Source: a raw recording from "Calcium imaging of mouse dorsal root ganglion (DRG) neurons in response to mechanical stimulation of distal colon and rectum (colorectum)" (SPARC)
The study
The authors remove mouse colorectum with its spinal nerves and dorsal root ganglia (DRGs) still connected, stimulate the colorectum mechanically and then chemically, and record which sensory neurons respond and in which ganglia.

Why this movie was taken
It is one of many recordings collected across ganglia, mice and stimuli, not chosen for what it shows. It films an L1 DRG of a 19.5-week female (zymosan group; treatment not described). The file name suggests graded colorectal distension, probably 15 to 60 mmHg; onset times are not recorded. VGLUT2 sensory neurons express GCaMP6f (brighter when calcium rises); only a small share serve the colon. Top: widefield fluorescence, reduced in size. Bottom: same field, aligned, showing each spot's rise over baseline relative to its surroundings (black none, white 4%), lightly smoothed. It hides field-wide changes; movement, focus shifts or debris can light it up, and rings or crescents during shifts are probably dust. 175 of 2100 frames kept (one in 12), about 35 s in all (timed from this mouse's other recordings), so brief events can be missed. Scale not recorded.

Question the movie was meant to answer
Do any neurons in this ganglion change calcium during the recording, and if so where and when?

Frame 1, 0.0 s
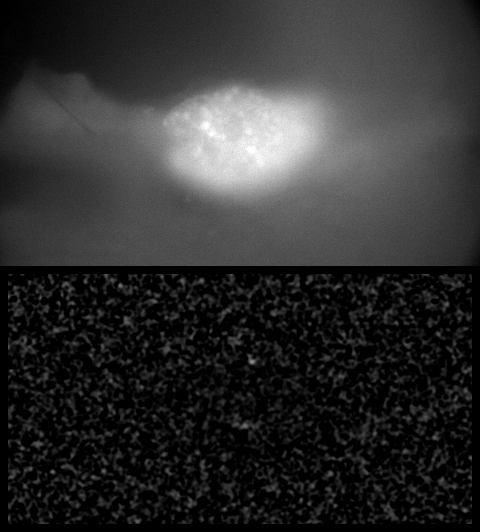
The L1 dorsal root ganglion is a cluster of sensory cell bodies, each sending one axon branch to the periphery and one to the spinal cord. VGLUT2 neurons, which include most nociceptors, carry GCaMP6f here. In colon afferents, stretch opens mechanosensitive channels in endings in the gut wall; spikes travel along the nerve, can invade the soma and open voltage-gated calcium channels there, and the incoming calcium brightens GCaMP. Each spike train typically gives a rise within a fraction of a second and a decay over a second or more. Distension, probably in graded steps, should therefore pick out the few L1 neurons that serve the colorectum.

At this moment the ganglion looks mostly quiet. Some somata, singly or in clusters, stand out against the diffuse glow of out-of-focus neighbours, but their brightness reflects reporter level, depth and resting calcium together, so it does not mark them as active. The change map is nearly all noise, apart from two weak spots within the ganglion, one near its upper margin and one in its lower half. These could be slight calcium elevations in single neurons, perhaps spontaneous, or chance noise or a small focus difference; one frame cannot decide.

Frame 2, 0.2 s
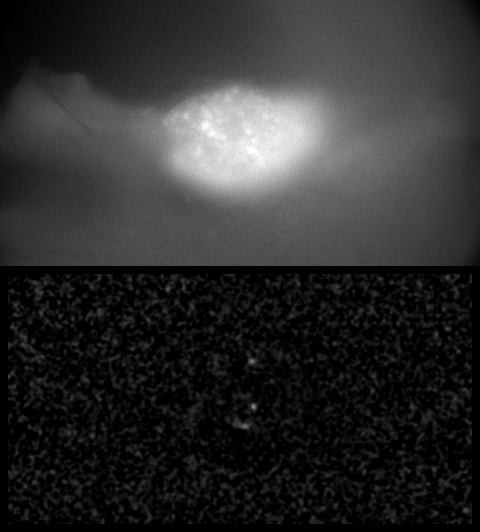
Two or three small spots in the ganglion may be carrying slightly raised calcium, while the rest of it stays quiet. The two weak spots from the first frame, one near the upper margin and one in the lower half, are still in place while the surrounding noise has changed. That makes chance noise a poorer explanation for them than it seemed at first.

A third spot, compact enough to be a single soma, now stands out between them, near the group of bright cell bodies in the lower half. A neuron firing a few spikes could brighten this fast, because calcium enters through voltage-gated channels in milliseconds and GCaMP6f follows within tens to hundreds of milliseconds. Still, the rise is small and seen only once, and a slight movement or focus change beside bright cells could mimic it. The lower spot's elongated shape also fits an edge effect. Nothing yet ties these spots to colorectal distension; ongoing firing is equally possible.

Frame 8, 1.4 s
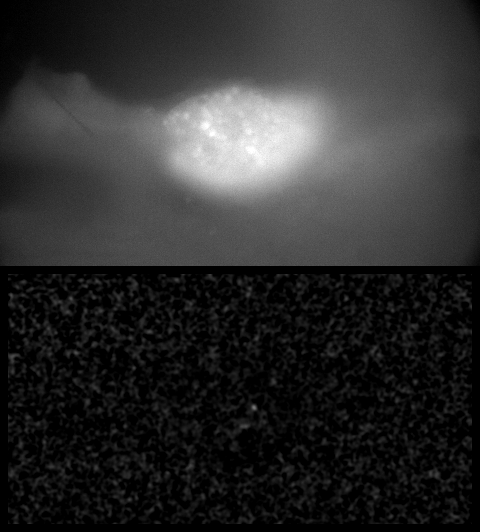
Two candidate neurons now behave differently, and one of them has probably fired again. The compact spot in the lower half peaks at about 0.4 s, dips by 0.8 s, rises again at 1.0 s to about 3% in the raw fluorescence, and has fallen back by 1.4 s. A second entry of calcium, carried in by one or a few spikes, explains that rebound better than slow clearance after a single burst.

The spot near the ganglion's upper margin holds for about half a second, weakens by 0.8 s and is lost in the noise from about 1.0 s. That time course suits a soma clearing calcium after a short burst, as pumps and mitochondria remove it and GCaMP6f releases it. It is as compact as the lower spot. The elongated patch below the lower spot only fades to a faint trace.

The ganglion barely moves during this second, so a shift is a poor explanation for the two compact signals. The lack of other active somata gives no sign that distension is recruiting colon afferents yet; ongoing activity is more likely.

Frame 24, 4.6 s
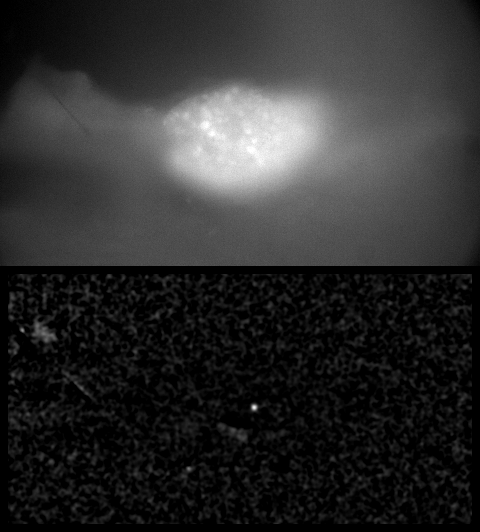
One neuron in the lower half of the ganglion is firing repeatedly, and each discharge leaves its own calcium transient. Its raw fluorescence jumps by about 2 to 3% at 2.2, 2.8 and 3.6 s, sags for a few tenths of a second after each jump, and is climbing again, to about 4%, at 4.6 s. In a related mouse preparation GCaMP6f transients in DRG somata followed single action potentials at up to 4 Hz (PMC6513768), so each jump here could be one spike or a short burst. When the gaps are shorter than the cell's clearance time the transients stack up, which makes the signal look like a slow climb.

The preparation also shifts, most clearly at 3.0 to 3.4 and at 4.6 s, when the tissue beside the ganglion and a fine dark line across it light up together. The broad patch below the neuron and the speck outside the ganglion are therefore doubtful. Movement could exaggerate single peaks, but the jumps at 2.2 and 3.6 s have no such shift at their onset. One active cell cannot show whether distension is on.

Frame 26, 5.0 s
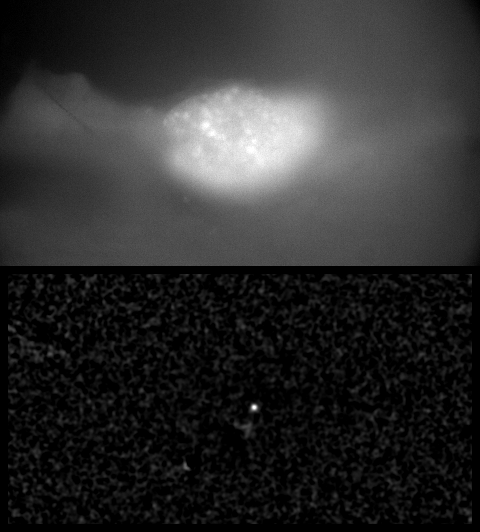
The lower-half neuron peaks and then starts to clear its calcium, and it remains the only convincing responder. Its raw fluorescence reaches about 5% above baseline at 4.8 s, its highest so far, and has eased to about 4% by 5.0 s. The tissue beside the ganglion and its dark line fade from 4.8 s and are back near baseline at 5.0 s. Because the neuron keeps rising as the tissue settles, movement is a poor explanation for the peak. This discharge began before the calcium of the previous one had fully cleared, so a few more or closer spikes could account for the extra height.

The patch below the neuron is still present and changes shape, and the speck outside the ganglion becomes a small hook, so both are probably left over from displacement or refocusing. With no other neuron joining, a distension response remains possible but unproven; the cell was already firing from the start of the recording, which favours ongoing activity.

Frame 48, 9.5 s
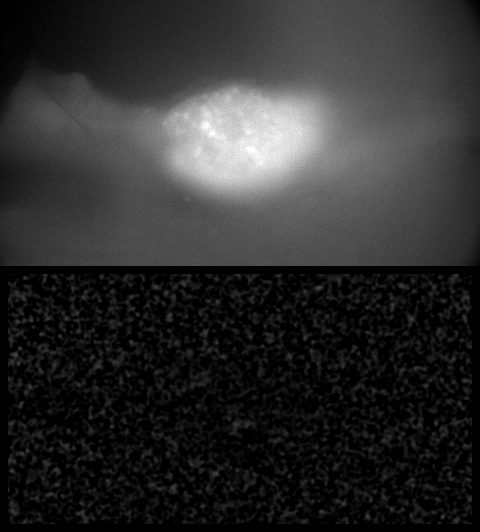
The active neuron fires several more times and then falls quiet. Its signal sags by 5.4 s and recovers at 5.8 s, drops again to a low point at 6.6 to 6.8 s, then leaps back to nearly 5% at 7.2 s; a smaller rise follows at 8.3 s, and it is lost in the noise by 9.5 s. Separate discharges, each reopening voltage-gated calcium channels, best explain these rebounds, because the neighbouring tissue does not light up with them and the ganglion stays almost still. Each fall takes about a second or less, so this cell clears calcium quickly, and only repeated firing could have kept its signal up for seconds.

A broader, fainter glow appears in the upper part of the ganglion, just above the brightest pair of cell bodies, from about 7.9 to 9.1 s. It is about twice as wide as the active spot. A deeper, blurred soma raising its calcium slowly could look like this, and so could a small focus change.

The discharges could be spontaneous or driven from the colorectum; without stimulus times their end cannot be tied to release of pressure.

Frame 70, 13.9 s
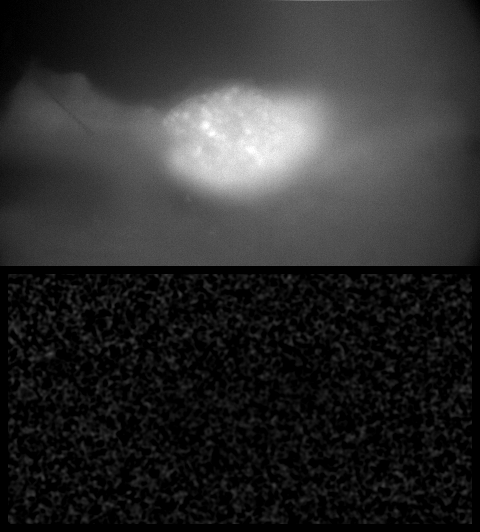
The neuron that was active earlier now fires only now and then. A compact signal returns at its position, just above the bright cell bodies, at 10.1 to 10.5 s (about 2%) and again at 12.5 to 12.9 s (about 2.5%), each jumping up within about 0.2 s and fading over half a second or so. That fast rise and slower fall is the shape of a calcium transient. Discharges that came about a second apart earlier are now about two seconds apart, so the cell is slowing rather than stopping abruptly.

At 10.3 to 10.5 s the neighbouring tissue and its dark line also light faintly, but the neuron brightens at 10.1 s, before they do; at 12.5 s the tissue signal is weaker still. Movement is therefore the poorer explanation for both.

The patch below it flickers and changes shape, most clearly at 11.7 s without the neuron, so it still looks like an edge effect rather than another responder. By 13.9 s no soma stands above the noise, so nothing shows distension recruiting a group of colon afferents here.

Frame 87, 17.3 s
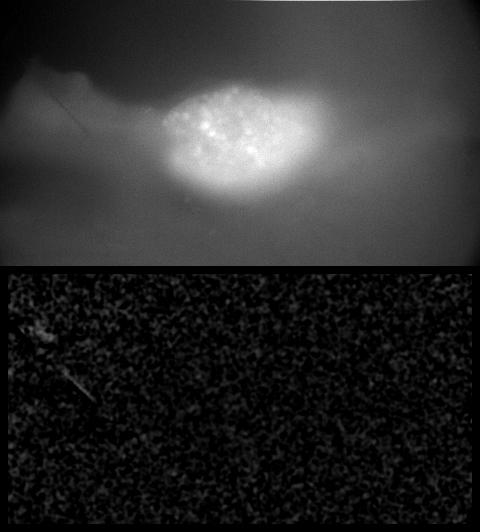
No neuron in this L1 ganglion shows a convincing new calcium rise, and the one that fired earlier stays quiet. Any remaining spiking is probably too sparse to lift somatic calcium above the noise, or falls between the sampled frames.

The ganglion itself creeps sideways from about 14 s, is furthest displaced, by a small fraction of a soma's width, near 16 s, and slips back by 17.3 s. The faint patch among the bright cell bodies below that neuron comes and goes over the same period, clearest from 16.1 to 16.7 s and gone by 17.3 s, and it changes shape. Slow displacement or refocusing of bright somata therefore explains it best, although weak activity in a deeper, blurred soma is possible.

At 17.3 s the neighbouring tissue and the dark line shift, yet no soma lights up. This weakens movement as an explanation for the neuron's earlier discharges. A slow build of tension on the nerves, as gut filling or distension would cause, could produce the creep, but it recruited no clear afferent here and its cause is unknown.

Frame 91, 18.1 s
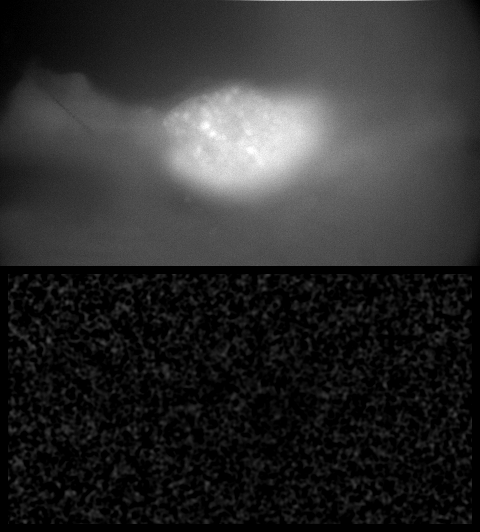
No neuron in this L1 ganglion shows a convincing calcium rise, and the cell that fired earlier stays silent while the preparation is tugged and then relaxes. The neighbouring tissue and its dark line stay displaced through 17.7 s, largely recover by 17.9 s and are back near baseline at 18.1 s.

The broad patch beside the bright cell bodies grows during this shift, at 17.5 and 17.7 s, with a darkened area next to it, and fades as the tissue returns. That pairing fits bright somata being displaced or refocused better than calcium entering one cell. A weak, blurred response in a deeper neuron remains possible.

The compact soma just above does not brighten with the patch, which further supports its earlier bursts as real firing. What caused the tug, gut contraction, distension or handling, is still unknown.

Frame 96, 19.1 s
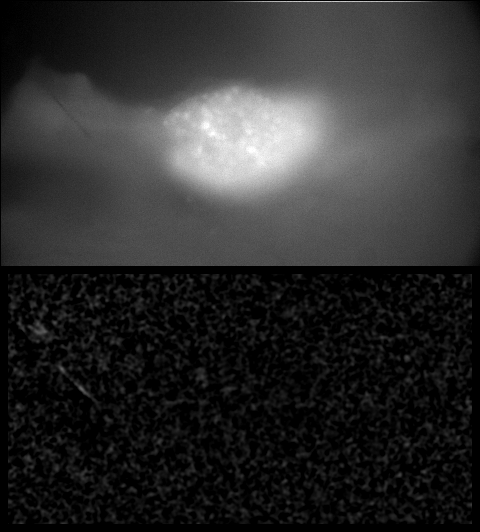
No neuron in this L1 ganglion shows a convincing calcium rise, and the cell that fired earlier remains quiet while the whole preparation is pulled to a new position. Between 18.5 and 18.9 s the ganglion jumps by roughly a seventh of a bright soma's width, and it stays there at 19.1 s. A jump that fast and then held is not slow drift. A step of colorectal pressure pulling on the attached nerves could do it; handling is the alternative.

The patch beside the bright cell bodies is present at 18.5 and 18.7 s, small and changing shape, and is nearly lost by 18.9 s. A darkened area lies next to it, so displacement or refocusing of bright somata remains its best explanation.

At 19.1 s the neighbouring tissue and its dark line also move, and a trace of signal appears just above the brightest pair of cell bodies. It is too faint to call a response, and it arrives with the movement. So far the pull has recruited no clear colon afferent.

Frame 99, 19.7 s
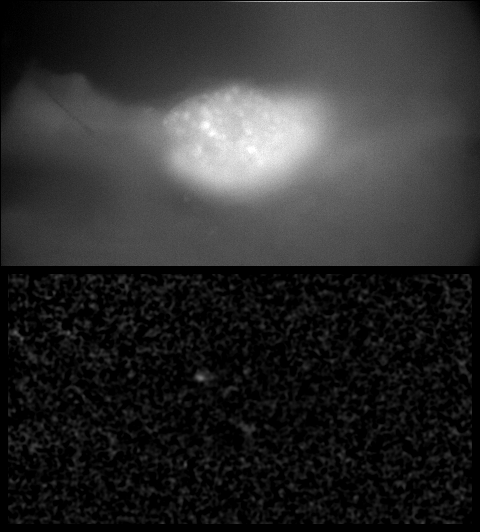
A neuron in the upper half of this L1 ganglion, near the end facing the neighbouring tissue, may be starting to fire. A trace of signal just above the brightest pair of cell bodies at 19.1 s strengthens in each sampled frame and becomes a clear spot by 19.7 s, about 2% in the raw fluorescence. A steady climb over about 0.6 s suits several spikes, each admitting calcium faster than the soma clears it. The spot is wider than the first responder's, about the size of a blurred cell body, and lies where a fainter glow appeared at about 8 to 9 s.

Movement cannot be dismissed. The neighbouring tissue quietens by 19.5 s, but the ganglion as a whole is still held in the position it jumped to at 18.7 s, just before the spot began. A step of gut distension could produce both the pull and a response of this kind; a focus change caused by the pull could also brighten one deep soma.

The position does not match the earlier active cell in the lower half, so this would be a second responder. A fainter patch among the lower bright somata at 19.7 s remains ambiguous.

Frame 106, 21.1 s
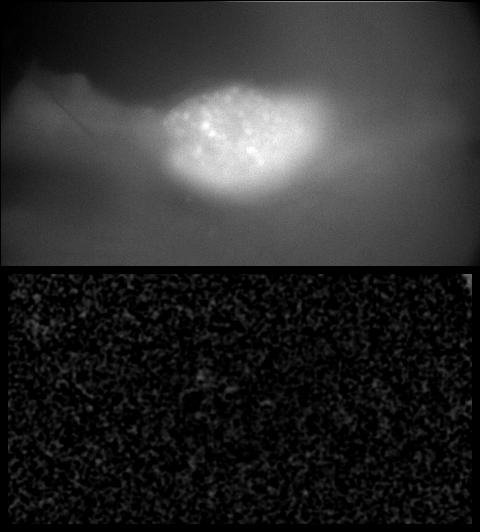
The upper-half candidate, above the brightest pair of cell bodies, peaks and then settles to a lower level rather than fading out. Its spot is brightest from 19.7 to 20.3 s, dims from 20.5 s and is still at about two thirds of its peak at 21.1 s. Spikes arriving early and then more sparsely, with pumps and buffers keeping pace, would give such a peak and plateau.

The signal widens as it continues, becoming rounder and more diffuse by 20.5 s. A blurred, deeper soma or a weakly active neighbour could look like this. So could displacement: the ganglion stays in the position it took at 18.7 s, thin arcs appear near the spot from 20.5 s, and the dark line in the neighbouring tissue lights faintly. The rise and plateau therefore cannot be separated cleanly from the held pull.

The lower patch is lost by 20.1 s. The first responder is silent, and no group of neurons joins, so recruitment by distension remains unproven.

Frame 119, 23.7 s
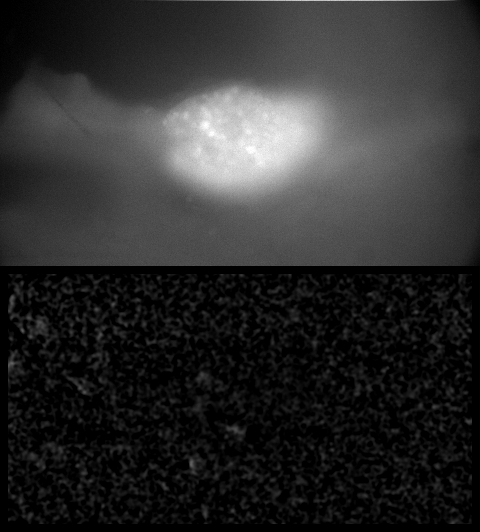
The lower-half neuron fires again after more than eight seconds of near silence. A compact spot appears at its position at 21.7 s, reaches about 3% in the raw fluorescence at 21.9 s, and fades through 22.1 to 22.5 s. Its place and width match the earlier transients, and the quick rise and half-second fall span several sampled frames, so a short discharge is much likelier than a passing particle. It does not share its timing with any shift of the tissue.

The upper-half candidate holds a low, fairly steady elevation, visible through 23.3 s and dimming at 23.7 s. Sparse continued firing balanced by clearance could do this. However, the whole ganglion stays displaced over the same period and drops back at about 23.5 s, so a focus change lasting as long as the pull explains the plateau about as well.

The neighbouring tissue shifts at 23.7 s, as the ganglion returns. The new lower patch and the speck outside the ganglion come with it and are probably movement. A pull held for nearly five seconds and then released would suit a pressure step.

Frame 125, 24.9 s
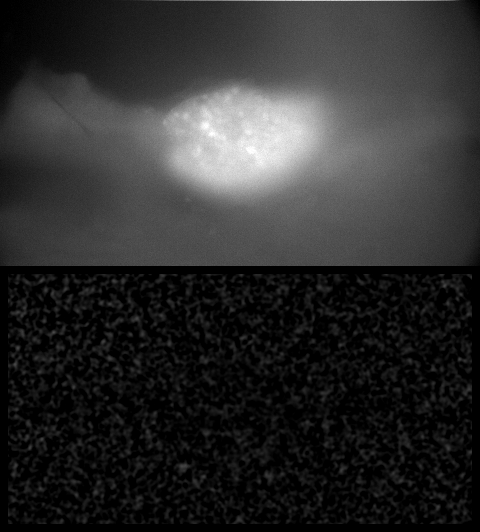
The upper-half candidate returns to near baseline, and no other neuron in this L1 ganglion takes over. Its spot, above the brightest pair of cell bodies, is only a trace at 23.9 s and is hardly distinguishable from noise afterwards. The elevation thus lasted a little over four seconds, beginning just after the ganglion was pulled to a new position and ending just after it was let go. That match has two readings: the cell fired while the gut was stretched and cleared its calcium on release, or the pull changed the focus of a bright, deep soma and the release restored it. Fluorescence at one spot cannot tell them apart.

The lower patch vanishes by 23.9 s as the tissue settles, which supports a movement origin. A weak, diffuse glow in the lower half at 24.3 s is brief and not soma-shaped, so it does not count as a response. The first responder also shows no return.

The preparation is now nearly still, back close to its position before the pull.

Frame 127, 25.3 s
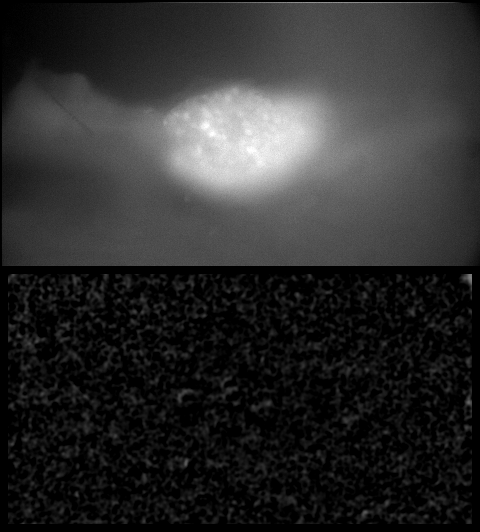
No neuron in this L1 ganglion shows a convincing calcium rise over these 0.4 s; both earlier responders stay near baseline while the preparation begins to move again. The speck outside the ganglion brightens at 25.1 s and shrinks by 25.3 s, with a faint trace along the dark line in the neighbouring tissue at 25.1 s. By 25.3 s the field has visibly shifted and two thin arcs appear in the upper half, near the brightest pair of cell bodies. A filling soma would give a compact spot rather than an open crescent, so the arcs are probably dust or edges left by the displacement, not a return of the upper-half neuron.

A very faint patch near the lower bright somata at 25.3 s barely exceeds the noise and coincides with the shift, so it does not show renewed firing in the first responder. If gut contraction or distension caused this movement, it has not yet recruited a visible afferent, but its source is unknown.

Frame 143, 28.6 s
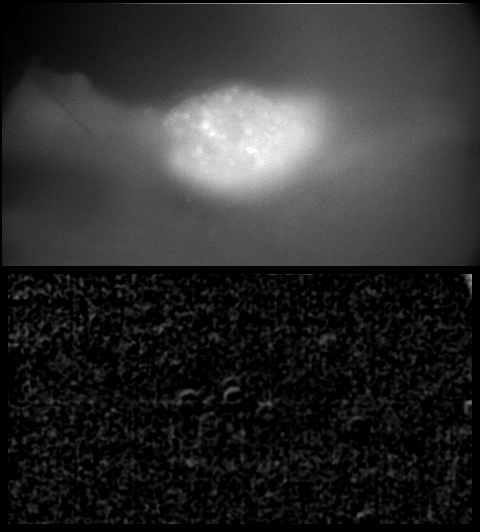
No neuron in this L1 ganglion gives a strong calcium signal over these 3.3 s. The first responder is silent. A weak glow returns just above the brightest pair of cell bodies, at the upper-half candidate's place, from 25.5 to 25.9 s and is gone by about 26.3 s. A brief discharge there is possible, but it comes straight after a jump of the field, so refocusing fits as well.

The ganglion has been pulled to a new position and held there. It moved by about a quarter of a bright soma's width within some 0.4 s around 25.2 s, then crept slightly further, to about a third by 28 s. The crescents in the upper half strengthen by 25.9 s and persist without filling in, which fits dust left behind by a displaced field rather than somata holding calcium. The dark line does not light up strongly, so ganglion and tissue have probably moved together.

So abrupt an onset argues against simple drift. Sustained gut distension could hold tension on the nerves this way. If so, this larger pull drives no lasting afferent signal here: the stretch may not excite these cells, or few colon-serving neurons may be in focus.

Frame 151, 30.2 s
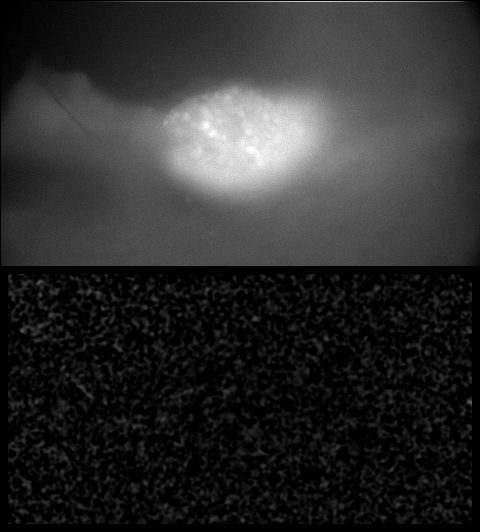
No neuron in this L1 ganglion shows a convincing calcium rise as the held displacement ends, and both earlier responders stay near baseline. The crescents persist through 29.8 s, weaken at 30.0 s and are nearly gone by 30.2 s without ever filling in like an active soma, which supports dust rather than calcium. The preparation therefore held its shifted position for just under five seconds and returned within roughly half a second.

This is the second such hold. The first, from 18.7 to about 23.4 s, lasted equally long, began about 6.6 s earlier and was about half as large. Equal holds of rising size fit graded distension: a related mouse preparation used pressure steps of 15 to 60 mmHg, 5 s each (PMC6513768). If these are pressure steps, the last and strongest has probably just been released. That is an inference from movement, since no pressure trace is available.

The small spot at 29.2 to 30.0 s matches the speck outside the ganglion. A very weak signal near the upper margin from 28.8 to 29.8 s barely exceeds the noise. Neither the hold nor its end clearly recruited a colon afferent.

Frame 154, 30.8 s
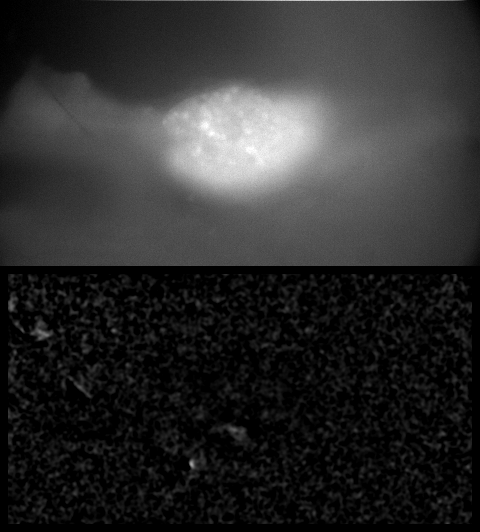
No neuron in this L1 ganglion shows a convincing calcium rise; both earlier responders stay near baseline while a brief tug follows the end of the held displacement. The ganglion is almost back in its earlier position at 30.4 s, but by 30.8 s the neighbouring tissue and its dark line have shifted, and the somata look slightly softer in the raw fluorescence.

The speck outside the ganglion lights up at 30.6 s, and the patch just below the lower bright somata returns faintly then and strengthens by 30.8 s. Because the speck lies beyond the cell bodies and cannot report neuronal firing, their closely timed rise supports displacement or refocusing for the patch too. It is irregular rather than soma-shaped, though weak firing in a deeper, blurred neuron cannot be ruled out.

A tug within a second of the release could be the tissue and nerves recoiling as tension is let off. Gut contraction is possible but less likely if the bath resembles that of a related preparation, which contained nifedipine (PMC6513768), a drug that relaxes gut muscle. So far the tug has recruited no visible colon afferent.

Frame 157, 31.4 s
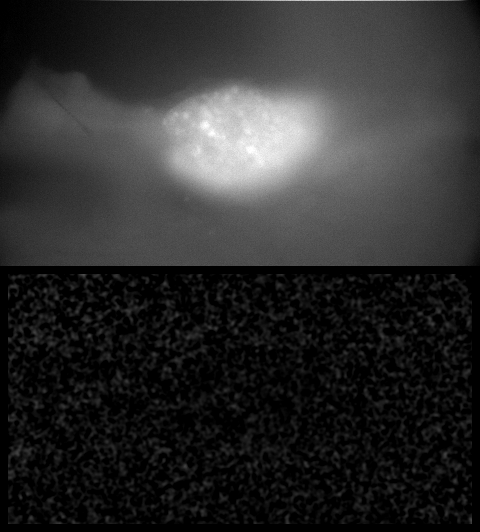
No neuron in this L1 ganglion raises its calcium as the brief tug relaxes, and both earlier responders stay near baseline. The neighbouring tissue and its dark line are still displaced at 31.0 s, mostly recovered at 31.2 s and back in place by 31.4 s. The patch below the lower bright somata fades over the same frames, which again favours displacement or refocusing. GCaMP6f could also dim within about half a second after a few spikes, so weak firing is not fully excluded. The speck outside the ganglion fades sooner, by 31.0 s, so the patch follows the neighbouring tissue more closely than the speck.

The tug lasted less than about a second. Colonic smooth muscle usually contracts and relaxes over seconds, so elastic recoil after the held pull, handling, bath flow or a pressure transient fits this speed better. By 31.4 s the ganglion is both still and quiet, with no visible delayed afferent response.

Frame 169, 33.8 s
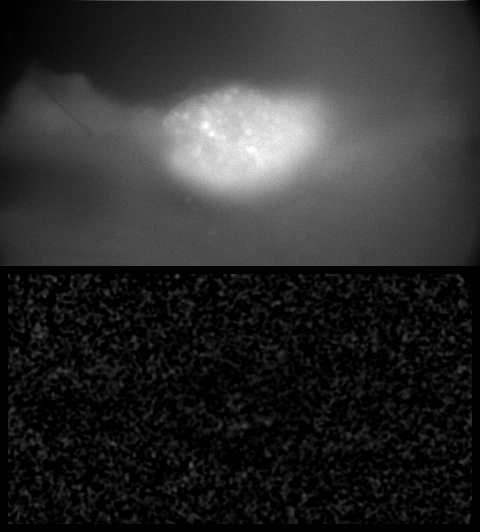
A neuron among the lower bright somata may have fired briefly, but the evidence is weak; both earlier responders stay near baseline. After a quiet second, the familiar patch beside those somata appears between 32.2 and 32.6 s, holds through 33.4 s and is only a trace by 33.8 s. A short spike train followed by calcium clearance could give this abrupt onset, roughly one-second hold and fall within 0.4 s.

The neighbouring tissue shows no clear shift while the patch is strongest. It and its dark line then begin to move at 33.8 s, with a faint return of the speck outside the ganglion, just as the patch fades. At 31.4 s I said the patch follows the neighbouring tissue; here it does not, so a blurred, deeper neuron is more plausible than I allowed. Still, its drawn-out shape and a slightly darkened area below it at 33.4 s also fit a small local refocusing of bright somata. No group of afferents joins it, so distension-driven recruitment remains unproven.

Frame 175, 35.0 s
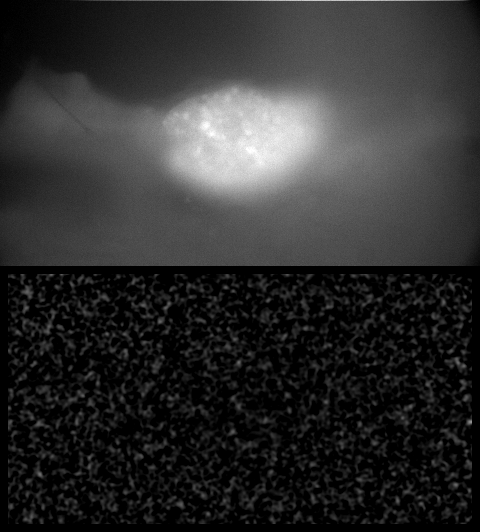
One small spot near the ganglion's upper margin brightens as the recording ends; both earlier responders stay near baseline. Once a last tug of the neighbouring tissue at 34.0 and 34.2 s relaxes, the spot appears from 34.4 s and holds at about 2% in the raw fluorescence through the final frame. A few spikes in one soma would do this. It begins as the tissue settles and has no decay to judge by, so a small focus change remains possible. The patch among the lower bright somata strengthens slightly with the tug and disappears with it, so the case for a deeper neuron there weakens.

Over 35 s, one lower-half neuron fired in repeated, discrete discharges that began before any clear pull on the tissue and became rarer, and one near the upper margin probably fired in the first second. A wider upper-half spot rose during one held pull and may be a responding neuron or a focus effect. The two long pulls look like distension steps, but without stimulus times no cell can be called a colon afferent.

